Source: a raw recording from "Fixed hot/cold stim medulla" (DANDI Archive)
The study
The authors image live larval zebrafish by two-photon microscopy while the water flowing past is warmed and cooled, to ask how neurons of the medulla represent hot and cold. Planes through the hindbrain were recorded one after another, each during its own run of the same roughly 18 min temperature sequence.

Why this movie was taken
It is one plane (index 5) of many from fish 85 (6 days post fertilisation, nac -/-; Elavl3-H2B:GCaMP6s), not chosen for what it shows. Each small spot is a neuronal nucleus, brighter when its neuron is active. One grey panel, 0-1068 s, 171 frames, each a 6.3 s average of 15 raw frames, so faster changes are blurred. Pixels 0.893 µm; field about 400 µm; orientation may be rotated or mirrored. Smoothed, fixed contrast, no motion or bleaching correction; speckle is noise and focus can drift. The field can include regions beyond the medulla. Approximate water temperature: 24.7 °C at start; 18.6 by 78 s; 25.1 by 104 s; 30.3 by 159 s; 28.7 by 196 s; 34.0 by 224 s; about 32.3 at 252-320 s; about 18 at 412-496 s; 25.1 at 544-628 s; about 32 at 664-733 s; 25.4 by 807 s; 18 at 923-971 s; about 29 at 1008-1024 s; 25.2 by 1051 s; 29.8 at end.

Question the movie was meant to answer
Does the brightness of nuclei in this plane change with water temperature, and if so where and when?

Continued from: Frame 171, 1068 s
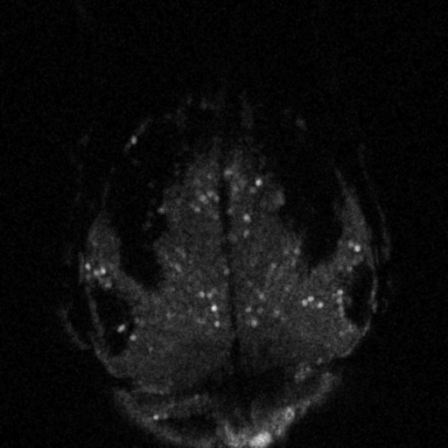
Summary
In this larval hindbrain, groups of neurons take turns responding to temperature change; their spiking is read out slowly through calcium entering the nucleus. Cooling recruits paired rostral lateral groups and scattered medial neurons (44-75, 339-408 and 886-930 s). During both cold holds at 18 °C, many medial neurons fade, probably by adaptation, while the lateral cores keep firing (414-490 and 923-974 s). Rewarming silences most of both sets, by 521-540 s and 986-993 s.

Warming recruits mirrored medial clusters and caudolateral margins, mostly in bursts of one or two 6 s frames (163, 634, 653 and 999-1005 s). Most of these cells are dim again by the next frame or two, even while water is still warming (659 s), so they probably mark rapid change or join a heat-evoked arousal. Relay from sensory ganglia, known from earlier zebrafish work, is a likely source, but no input pathway is visible here.

The lateral groups are not purely cold-driven: a subset also fired at 94 s during rewarming. The lateral neurons active near 34 °C (213-226 s) lie beside the lateral cavities, outside those cores. Arousal or movement probably adds to some bursts.

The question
Partly answered. Nuclear brightness does change with temperature, most convincingly for cold. Rostral lateral nuclei on both sides brighten during all three coolings to about 18 °C, stay bright through both long holds, and dim on the two later rewarmings while the tissue is largely in register (383-521 and 848-993 s). Many medial nuclei brighten more briefly. Neighbouring planes of the same fish, recorded separately, respond to the same three coolings.

Warm responses are less certain. The plane often shifts during warming, but bursts at comparable points of the ramps in neighbouring planes make chance unlikely. The plane also moves to another depth during the 25 °C hold (544-628 s), so activity there cannot be compared cell by cell with the rest. Without behaviour or motion correction, tuning of single cells remains unproven.

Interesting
1. The lateral response depends on the direction of change. Near 22 °C these groups are bright while cooling (about 50, 386 and 886 s) but have lost most of their signal when rewarming passes the same temperature (521 s). Slow calcium clearance would produce the opposite error. In both coolings from about 32 °C they begin firing near 27 °C. They may compare current with recent temperature, or be inhibited by warming. Fairly sure of the difference, unsure of the mechanism; test with identical steps up and down to the same holding temperature.

2. Single nuclei carry opposite, repeatable signals. One beside the midline lights late in all three coolings (from about 75, 452 and 930 s) and dims on rewarming; one at the neuropil edge lights late in both 32 °C holds (from about 257 and 703 s), stays on into the cooling, and switches off near 24-26 °C. Both probably hold temperature over tens of seconds, perhaps to set a slow behavioural state. Moderate confidence, as the positions match but depth varies; test with holds of different lengths, volumetric imaging and transmitter labels.

3. Well over a hundred nuclei fire together at 999 s, when water warms rapidly from 18 °C. The adjacent plane surges at the same point in its own run, and other planes brighten at the final rise where this one does not. This could be rebound from cold, a response to fast warming, or a struggle evoked by it. The surge is clear, its cause is not; test by recording tail movement or motor nerves while varying starting temperature and step size.

